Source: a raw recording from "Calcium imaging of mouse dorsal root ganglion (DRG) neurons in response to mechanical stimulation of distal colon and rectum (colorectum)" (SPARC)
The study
The authors image mouse dorsal root ganglia (DRG) ex vivo, still connected to the distal colon and rectum, to characterise how colorectal sensory neurons respond to mechanical and chemical stimuli and to map where those neurons lie across thoracolumbar and lumbosacral ganglia.

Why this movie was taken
It is one of many routine recordings, made ganglion by ganglion and stimulus by stimulus, and was not chosen for what it shows. It films the L2 DRG of an 18-week male mouse (zymosan group; treatment not explained). VGLUT2 sensory neurons express GCaMP6f, brighter when calcium rises; only a small share of them serve the colon. The stimulus, inferred from the file name, is probably graded colorectal distension (15 to 60 mmHg); onset times are not recorded. Top: widefield fluorescence, reduced in size. Bottom: the same field, aligned, showing each spot's rise over baseline relative to its surroundings (black none, white 5%), lightly smoothed. It hides field-wide changes; focus shifts, movement, debris or dust can light it up. 175 frames, 0 to 34.8 s, one in 12 of 2100 kept, so brief events can be missed. Scale not recorded; the record's frame rate does not fit this file.

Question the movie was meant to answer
Does fluorescence in any individual neurons change during the recording, and if so where and when?

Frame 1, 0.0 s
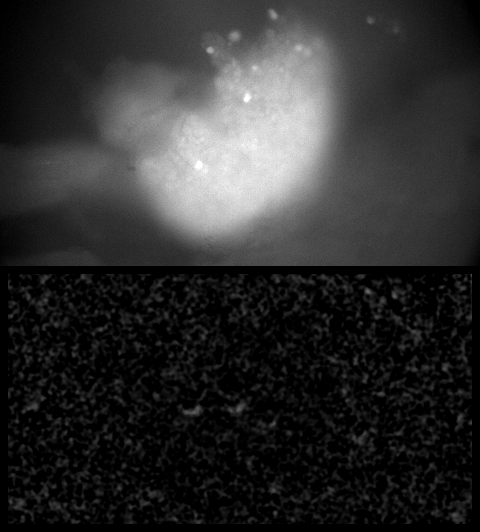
The L2 dorsal root ganglion holds the cell bodies of sensory neurons, each pseudounipolar, with one axon branch running to peripheral tissue and the other to the spinal cord. Most serve skin, muscle or other targets; in mice, the small colonic share at this level typically reaches the gut through the lumbar splanchnic nerves. When the colon wall stretches, mechanosensitive endings depolarise and fire. Spikes that invade the soma open voltage-gated calcium channels, and GCaMP6f in the VGLUT2 neurons brightens. The probable graded distension would therefore test which cell bodies receive colonic input, and at what pressure.

For now the ganglion appears largely quiet. Its neurons form a dense, glowing mass, with a paler strand at one side that is probably a nerve or root, and individual somata are resolved mainly near the notch and along the upper margin. Two cells are much brighter than their neighbours, but neither stands out in the rise map, so their brightness may reflect high GCaMP expression, sustained calcium or poor health rather than a new response. Two faint crescents in the central ganglion rise slightly above the noise; their shape suits a small tissue shift at least as well as weak calcium entry.

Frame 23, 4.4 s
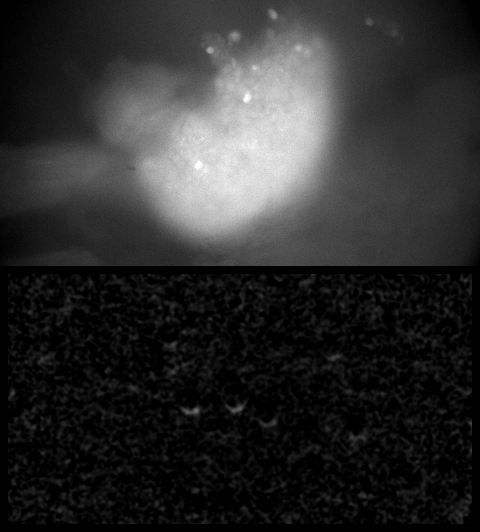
No resolved neuron in the L2 ganglion shows a convincing calcium response over these 4.4 s, and the ganglion itself lies almost perfectly still. A spiking soma would be expected to brighten as a rounded, cell-sized patch, then fade as calcium is pumped out and buffered. The nearest thing is a very weak, rounded spot below the lower bright cell, about half a percent brighter until 3.4 s than afterwards; it lies close to the detection limit, so low-rate firing there is only a guess. The central crescents persist, joined by fainter ones that curve the same way, including one beyond the ganglion's edge where no neurons are resolved. That repetition points to fixed dust shadows, not calcium.

The farther pair of outlying cells sways back and forth by up to half a cell width while the ganglion stays put. These cells are therefore loosely held, probably in connective tissue stirred by the bath, so their small movements say little about forces on the ganglion.

The two bright cells stay steady, so they are not newly active, though high resting calcium remains possible. Colonic afferents may be unstimulated, below threshold, out of focus or absent from the visible surface.

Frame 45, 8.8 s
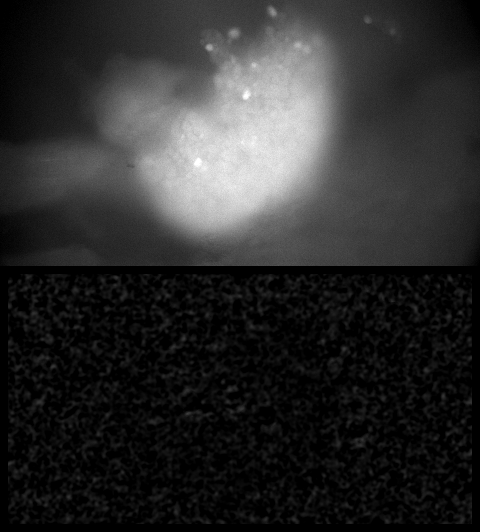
No individual neuron in the L2 ganglion shows a convincing calcium rise over this interval; what changes is the position of the tissue. The whole ganglion and the isolated cells beyond its edge shift together by less than a cell width, mostly between 6.6 and 7.4 s. The crescents fade over the same step and are almost gone by 8.8 s, as expected of fixed dust shadows and not of calcium being cleared from neurons.

Just before the shift, a long patch flares along the ganglion's outer upper margin, and a small spot appears at one outlying cell. Both are gone by 7.4 s. The patch is not soma-shaped and fits movement of the edge; the spot is cell-sized, but too weak and too closely timed with the movement to call a response.

The displacement could come from colonic movement pulling on the attached nerve, which might accompany distension, or from bath flow. It does not establish stimulus onset.

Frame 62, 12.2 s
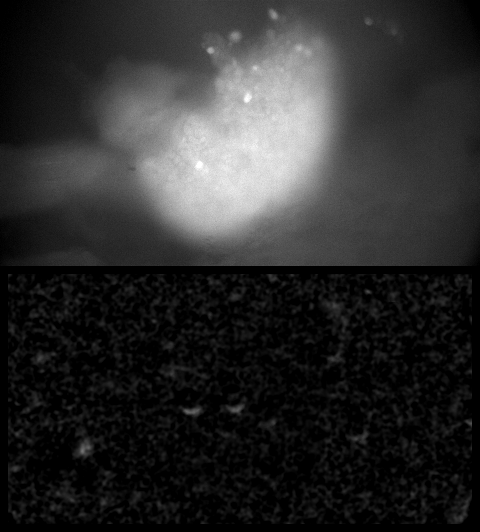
The neurons of the L2 ganglion still show no convincing individual calcium response; the tissue now moves back to where it began. The ganglion and nearby outlying cells return together by about a third of a cell width, slowly from 9 s and then mostly between 10.4 and 11.0 s, which undoes the earlier shift. The paired crescents, faint from 9.4 s, sharpen again with this return and then hold steady, strengthening the fixed-dust explanation. The upper outer margin and one outlying cell also light faintly from 11.0 s; that cell sways on its own, so movement explains it better than firing.

The one patch with a roughly cell-like shape lies near the pale strand, probably a nerve or root. It appears at 9.4 s, fades, and returns more strongly at 12.2 s beside a dark partner. No soma is resolved there, and axonal calcium would more likely follow a fibre, so loose out-of-focus tissue moving there seems likelier.

The whole excursion lasted about 4.4 s. Colonic distension tugging on the nerve could produce it, but bath motion could look the same.

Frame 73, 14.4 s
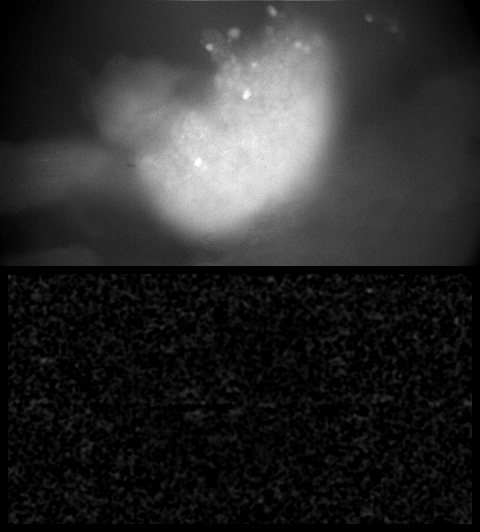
No neuron in the L2 ganglion shows a convincing calcium rise, and the last cell-like candidate now looks weaker. The patch on the pale strand stays visible at 12.6 s, is lost by 13.0 s, then flickers faintly before sinking into the noise by 14.4 s. Its main drop coincides with loss of the glow along the distant upper margin. A calcium transient in one cell or fibre bundle need not share that timing, so movement of loose tissue probably explains both better than firing.

The ganglion, nearby outlying cells and speck by the strand set off together toward the upper margin again from 12.6 s, covering about a third of a cell width, and the crescents fade as they do. This is the same direction as the 6.6 s shift, so the ganglion is being displaced a second time after its return. Slow distension or contraction of the colon could pull it this way, as could bath flow. The two bright cells remain steady, so even if the colon is pulling on the nerve, no resolved soma visibly responds.

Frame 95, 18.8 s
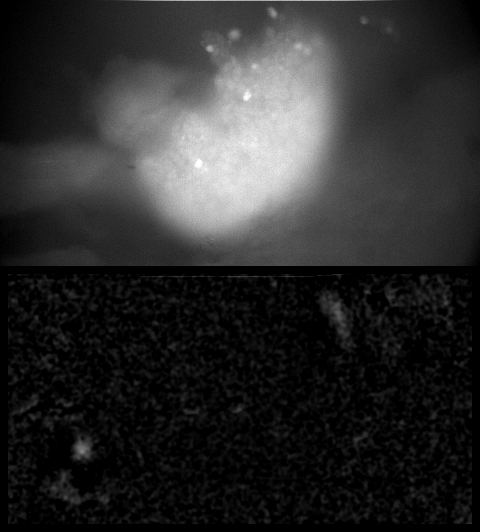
The L2 ganglion is pulled further and then let go, still with no convincing calcium response in any resolved neuron. It creeps to about half a cell width from its starting position by 16.8 s, then springs most of the way back within 0.2 s, by 17.2 s; the crescents strengthen and then flip with it, as fixed dust shadows should. This excursion lasts about 4.4 s, like the first at 6.6 to 11.0 s, but is larger. Earlier work on this kind of preparation used rising 5 s pressure steps (PMC6513768), and successive steps tugging on the nerve would look like this, so distension is now likelier than bath flow, though no pressure is recorded here.

The farther outlying pair swings toward the ganglion at 17.6 s, while the ganglion is nearly still, and again at 18.8 s as the ganglion starts to shift. At 18.8 s a rounded patch brightens beside the pale strand with a dark neighbour, and the outer upper margin glows. No soma is resolved at the strand, and the patch tends to brighten when the pair sways inward, so loose tissue moving out of focus explains it better than axonal calcium.

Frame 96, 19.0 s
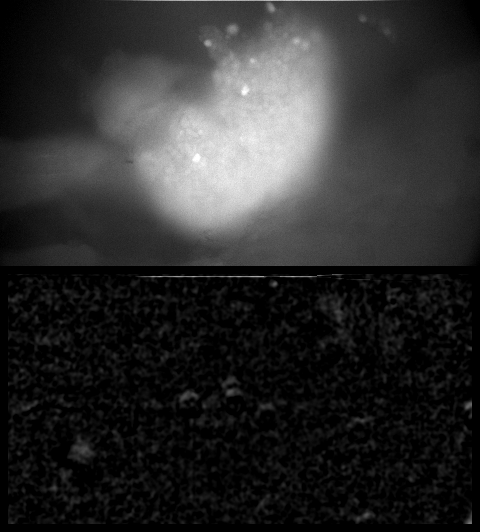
The L2 ganglion is jerked along by a sudden pull, and no resolved neuron shows a convincing calcium response. In 0.2 s its cells, the nearby outlying cells and a dark speck beside the pale strand all move together by about two-thirds of a cell width toward the outer upper margin, the same direction as the two slower excursions before it. The ganglion and strand travel as one body, as expected if tension reaches them through the attached nerve or connective tissue. The farther outlying pair moves less. A step of colonic distension could supply the pull, but a bath or stage disturbance cannot be ruled out from this jump alone.

The patch by the strand and the upper-margin glow both dim during the jerk. GCaMP6f can fade nearly this fast, so speed alone does not exclude calcium, but their shared timing again favours movement. Central crescents return, as fixed dust shadows should after such a shift. A small spot coincides with one displaced outlying cell that has reached the edge of view, so it is probably an edge effect. The two bright cells show no clear rise.

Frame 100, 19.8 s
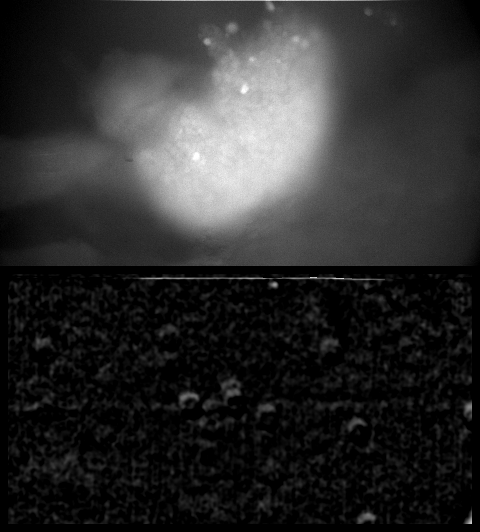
The L2 ganglion has nearly settled after the jerk while the tissue around it recoils, and no resolved neuron shows a convincing calcium rise. The two bright cells drift only slightly and do not brighten. The farther outlying pair, which had been drawn toward the ganglion and lagged in the jerk, springs outward by about a cell width, mostly by 19.2 s. Such a lag and catch-up suggests that these cells sit in compliant connective tissue, relaxing elastically as tension redistributes. A tug from the colon could start this, but so could a bath or stage disturbance.

The rounded patch by the strand is gone by 19.2 s, with only faint diffuse glow later, so it shows no sustained calcium response. The crescents sharpen and then hold, and matching ones appear at the outer margin and beyond the ganglion, as fixed dust shadows should when the tissue rests off its reference position. The spot at the outlying cell also persists, probably from residual displacement, though weak calcium there cannot be excluded.

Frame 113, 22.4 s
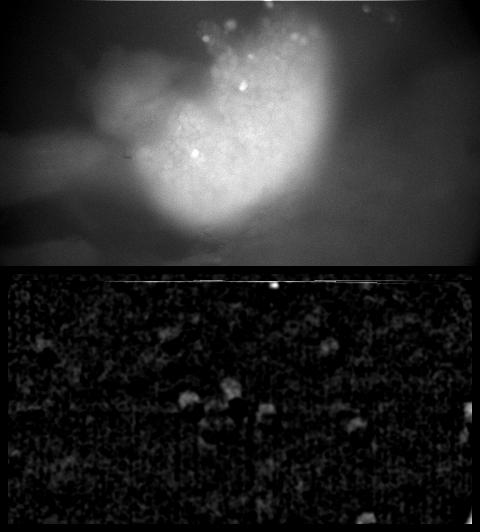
The L2 ganglion creeps further after the jerk, and none of its resolved neurons shows a convincing calcium rise. Its two bright cells, the nearby outlying cells and the speck by the strand shift together toward the upper margin by less than half a cell width, slowing steadily until they almost stop near 22.4 s. A fast pull followed by decelerating creep is how viscoelastic tissue behaves under a held load. A distended or tonically contracting colon could hold that load; a brief knock to the bath or stage would be less likely to. The farther outlying pair travels with the ganglion on average but keeps up its own small sway.

The central crescents fill into rounder patches beside dark partners, as fixed dust shadows should with a larger offset; their more cell-like shape is not evidence of firing.

The spot at the outlying cell by the upper margin strengthens gradually through 22.4 s. Slow calcium accumulation is possible, but the cell is now cut by the edge of view and its spot grows as the drift carries it outward, so displacement is likelier.

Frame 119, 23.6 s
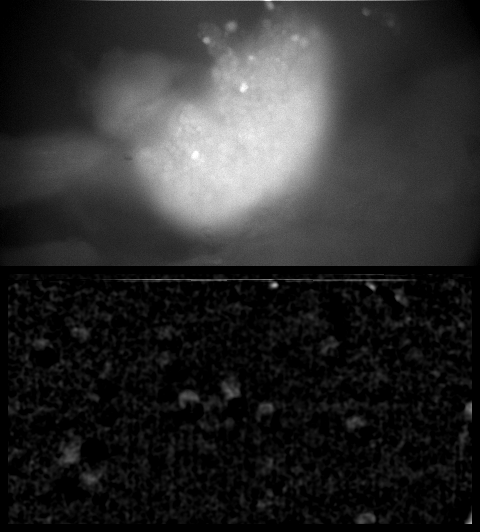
The L2 ganglion holds its displaced position for about a second and then begins to give way, and none of its resolved neurons shows a convincing calcium rise. Its two bright cells stay put until 23.4 s, then move slightly away from the upper margin by 23.6 s, without clear brightening. The farther outlying pair also shifts, but by no more than its continual sway, so it gives no evidence of leading the ganglion.

Most of the new signal appears only between 23.4 and 23.6 s. Two patches light along the lower side of the pale strand, one beside a dark partner, while spots appear at the displaced outlying pair. Axonal calcium cannot be excluded, but no soma is resolved there and the paired loss and gain fits displacement better. The outlying cell by the upper margin stops gaining signal once the creep ends, weakening the case for slow calcium accumulation.

The plateau fits a load that has been held steady and is now starting to fall, as at the end of a distension step; a bath disturbance remains possible.

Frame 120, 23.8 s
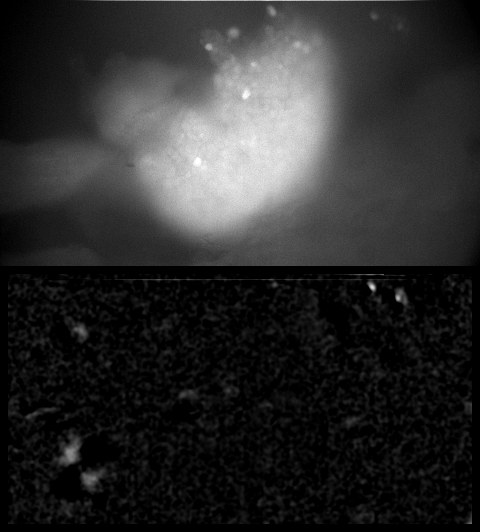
The L2 ganglion snaps back from its displaced position as the pull on it releases, and no resolved neuron shows a convincing calcium rise. Within 0.2 s, its two bright cells, the nearby outlying cells and the dark speck by the strand move together by nearly a cell width, away from the upper margin. The ganglion had been displaced for about 4.8 s. This is its third and largest excursion, each lasting 4 to 5 s, so a fall in colonic pressure at the end of a graded step is the likeliest cause; a bath or stage disturbance would have to copy that pattern. The farther outlying pair swings mainly outward, well beyond its usual sway, so it moves independently, as cells held in compliant tissue might.

The central crescents fade as the ganglion nears the map's baseline position, and the spot at the outlying cell by the upper margin nearly vanishes with them. That further weakens slow calcium accumulation there. The two patches along the strand strengthen beside dark partners. At 18.8 s, when the pair swung inward, bright and dark were arranged the other way round, so loose tissue swaying out of focus fits better than axonal calcium.

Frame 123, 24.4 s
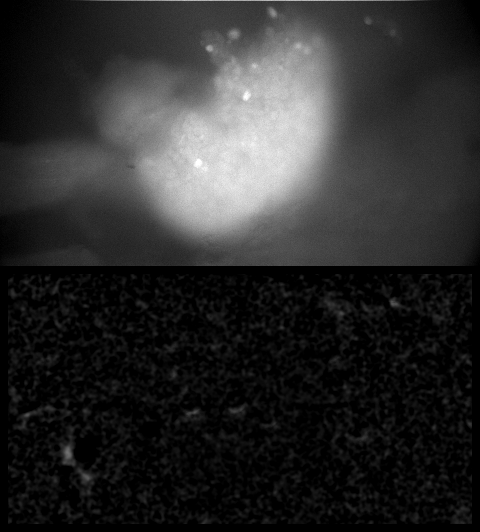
The L2 ganglion settles after its release, with no convincing calcium rise in any resolved neuron. Its two bright cells, the nearby outlying cells and the speck by the strand ease a small fraction of a cell width farther from the upper margin, without clear brightening. The farther outlying pair swings back toward the ganglion by about a cell width, mostly by 24.2 s, and its signals collapse as it moves. That coupling supports displacement over firing, and the swing-and-return fits cells held in elastic tissue.

The central crescents flip curvature by 24.0 s and then sharpen, because the ganglion is relaxing past the map's baseline position toward where it lay at the start of the recording. Both patches on the strand shrink to a thin rim around a dark partner as the swaying slows; calcium clearing from axons could be this quick, but would not explain the paired loss. Faint glow returns at the outer upper margin, as in earlier movements.

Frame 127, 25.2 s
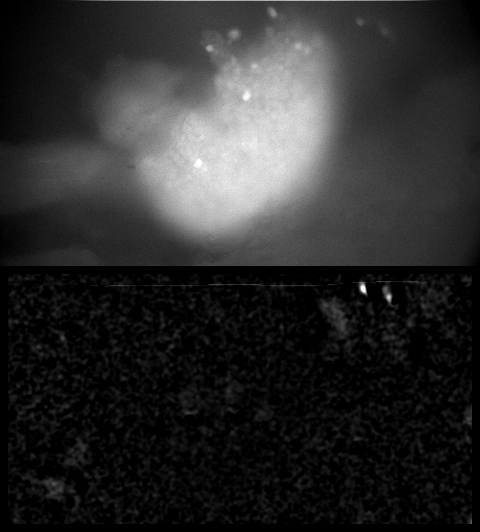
The loose tissue beside the L2 ganglion is pulled again after a brief rest, and no resolved neuron shows a convincing calcium rise. The outlying pair only sways slightly until 25.0 s, then shifts about a cell width toward the ganglion by 25.2 s, its largest swing so far, while the two bright cells and the speck by the strand barely move. The strong paired signals lie where these cells arrive, beside dark areas, so displacement explains them better than two neurons firing together.

The pair also swung toward the ganglion by 18.8 s, just before the first jerk, but it did the same at 17.6 s without a jerk following at once. A pull may therefore sometimes reach this slack tissue before the ganglion, though the link is loose. A new step of colonic distension could be starting, as could a bath disturbance.

The strand's patches fade to diffuse glow and the upper outer margin brightens broadly, with the same timing as the swing, so they fit moving tissue rather than individual calcium transients. A small dark shadow lies over the ganglion's margin near the strand from 24.4 to 25.0 s, probably debris in the bath.

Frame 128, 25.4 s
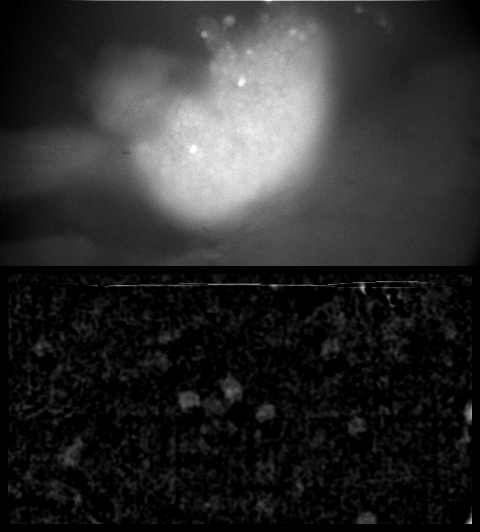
The L2 ganglion is yanked toward its upper margin in the largest jerk so far, with no convincing calcium rise in any resolved neuron. Within 0.2 s its two bright cells, the nearby outlying cells and the speck by the strand move together by nearly two cell widths, and one outlying cell reaches the edge of view. The bright cells do not clearly brighten. The farther outlying pair moves the same way but somewhat less.

This is the fourth excursion in one direction, each larger than the last and starting roughly 6 s after the one before. Graded distension in this kind of preparation was given as 5 s steps of 15, 30, 45 and 60 mmHg through computer-controlled valves (PMC6513768), so the ganglion is most likely being tugged by the last and highest step. The abrupt start suits a valve filling the colon better than smooth muscle contracting. No pressure trace confirms it.

Several rounded, soma-sized patches now light almost together. Similar ones lie beyond the ganglion, where no neurons are resolved, so fixed dust under a larger offset explains them better than synchronous firing.

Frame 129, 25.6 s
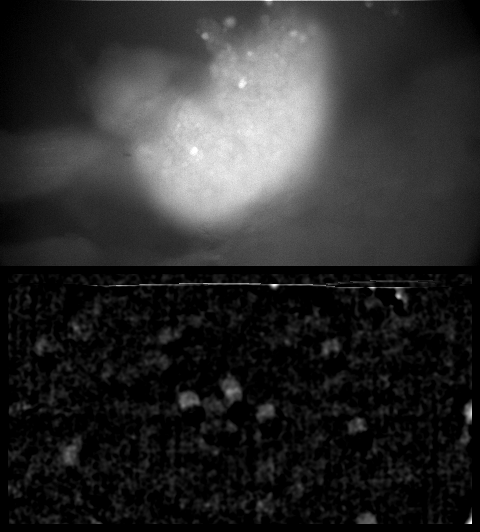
The L2 ganglion begins to ease back after its largest jerk while the looser tissue beside it recoils, and no resolved neuron shows a convincing calcium rise. The two bright cells, the nearby outlying cells and the speck by the strand all retreat from the upper margin by a fraction of a cell width, without clear brightening. The farther outlying pair instead swings outward by more than a cell width. It also sprang outward just after the 19.0 s jerk, so this repeat strengthens the idea that compliant connective tissue stores and releases strain around a stiffer ganglion. The pair's signals move with it beside dark areas, as displacement predicts.

The soma-sized patches persist and sharpen slightly. Sustained firing could also persist, but their dark partners and their presence beyond the ganglion still favour fixed dust. Tension has only partly relaxed, and its source, colon or bath, remains unresolved.

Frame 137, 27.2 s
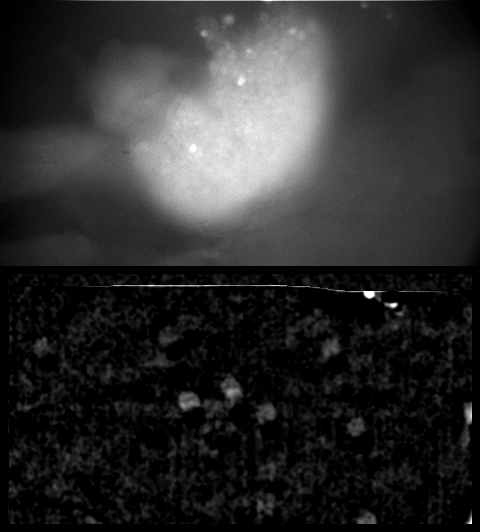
The L2 ganglion is pulled slowly toward its upper margin again, so the easing at 25.6 s was only a brief rebound; no resolved neuron shows a convincing calcium rise. Its two bright cells, the nearby outlying cells and the speck by the strand creep together by less than half a cell width, without clear brightening. The farther outlying pair swings inward by about a cell width at 25.8 s, back outward at 26.0 s, then settles, a damped oscillation. Jerk, recoil and creep also followed one another after 19.0 s, as viscoelastic tissue under a held load would behave. A colon kept distended could hold that load.

Where the ganglion's margin meets the strand, a small spot lights faintly between 26.2 and 26.8 s, and is then covered by a dark, blurred shadow. The shadow is probably debris floating above the tissue, and it makes the spot too uncertain to call a calcium rise.

The pair's signals hold as the cells rest displaced, which favours position over firing. The patch below the strand fades over about a second, probably as loose tissue settles. The central soma-sized patches barely change, consistent with fixed dust.

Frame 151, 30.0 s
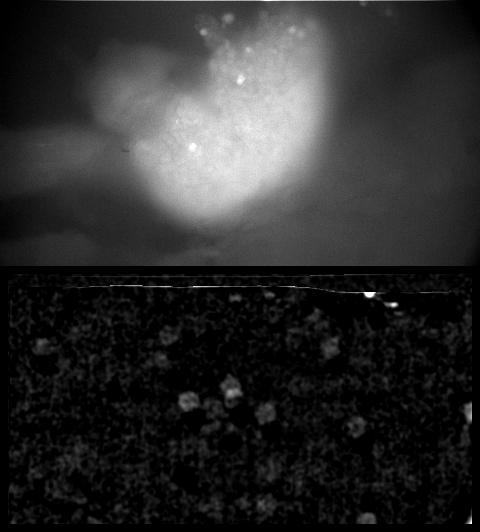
A neuron at the margin of the L2 ganglion, where it meets the strand, may fire in this interval. A small spot appears by 28.0 s, reaches about 2.4% above its surroundings at 28.4 s, and fades to a fraction of that by 29.8 s. The rise within about half a second and decay over one to two seconds suit GCaMP6f reporting a burst of spikes. A dark, blurred shadow lay over the spot at 27.4 s, then slides away across the ganglion; it is probably debris drifting in the bath. The shadow hides when the rise began, but the spot stays fixed on the tissue after the shadow has left, so passing debris does not explain it all. It is smaller than most resolved somata and no soma is resolved beneath it, so the cell probably lies partly hidden.

The ganglion creeps a small fraction of a cell width farther toward its upper margin and almost stops, as under a steady load. If that load is held distension, a high-threshold colonic afferent is one possible identity for the cell; ongoing firing unrelated to the colon is another.

The two bright cells stay steady, and the farther pair's signals and the central patches persist with the displacement, favouring position and fixed dust over firing.

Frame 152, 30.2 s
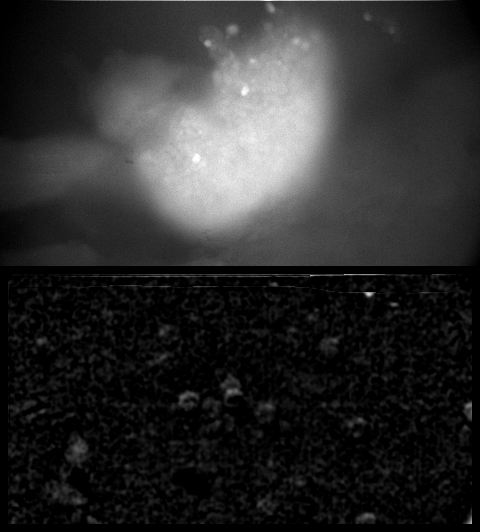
The L2 ganglion is abruptly released from its held pull, and the small active spot at its margin travels with it. Within 0.2 s the two bright cells, the nearby outlying cells and the speck by the strand move together by more than a cell width away from the upper margin, bringing back the outlying cell lost at the edge of view. The spot, now near 1%, keeps its place beside them. A shadow fixed on the optics or drifting in the bath would not, so it belongs to the tissue, probably a neuron still holding raised calcium. The bright cells do not clearly brighten. The farther outlying pair moves the same way and slightly more.

The displacement lasted about 4.9 s, as a 5 s pressure step would, so colonic pressure falling is the likeliest cause of the release.

The central soma-sized patches dim and shrink toward crescents as the displacement falls, which sustained firing would not explain but fixed dust does. Two diffuse patches appear along the strand's lower side with a dark area between them, and the absence of resolved somata there favours moving loose tissue over axonal calcium.

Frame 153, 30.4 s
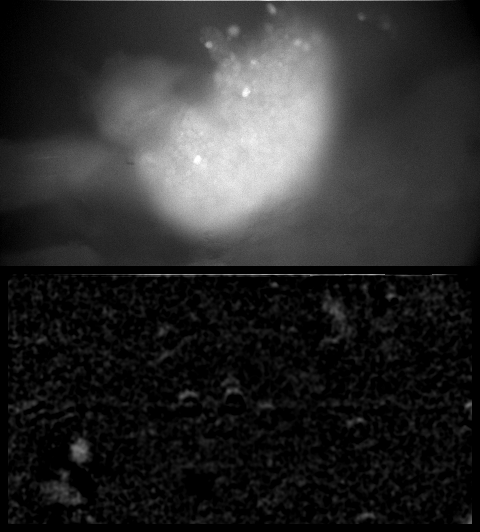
The L2 ganglion settles after its release while the looser tissue beside it recoils, and the margin spot stays faintly raised, near 1%, with no sign of a new rise elsewhere in the ganglion. The two bright cells, the nearby outlying cells and the speck by the strand ease together by a small fraction of a cell width, farther from the upper margin, without clear brightening. The farther outlying pair instead swings about a cell width toward the ganglion, and its signals nearly vanish. A similar swing and loss followed the 23.8 s release, so this repeat supports elastic connective tissue around a stiffer ganglion and displacement rather than firing.

The central patches thin to crescents over dark partners, as fixed dust should near the map's baseline position. Both patches at the strand's lower side strengthen, the upper one becoming rounded beside a dark partner. The same arrangement appeared at 18.8 s, when the pair also swung inward, and the reverse at 23.8 s, when it swung outward. Loose tissue moving out of focus therefore explains these patches better than axonal calcium.

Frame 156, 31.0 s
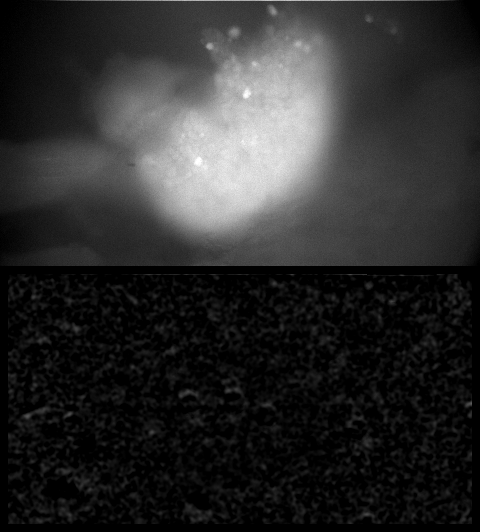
The L2 ganglion comes nearly to rest after its release, with the margin spot still faintly raised at about 1% and no other convincing calcium rise. Calcium at that spot has therefore outlasted the pull by nearly a second, which could mean slow clearance or continued low-rate firing. The two bright cells and the speck by the strand ease only slightly farther from the upper margin. The farther outlying pair swings outward by about a cell width by 30.8 s, then slightly back, like a rebound added to its continual sway.

The rounded patch by the strand weakens at 30.6 s and is gone by 30.8 s, as are the lower patch and most of the distant outer-margin glow. GCaMP6f could fade this quickly, but the shared loss as the pair swings outward favours movement. The dark shadow that crossed the ganglion is leaving over its lower margin, as floating debris would.

A thin streak along the strand's upper edge at 31.0 s follows its fibres, as axonal calcium might, but a slight edge shift is likelier.

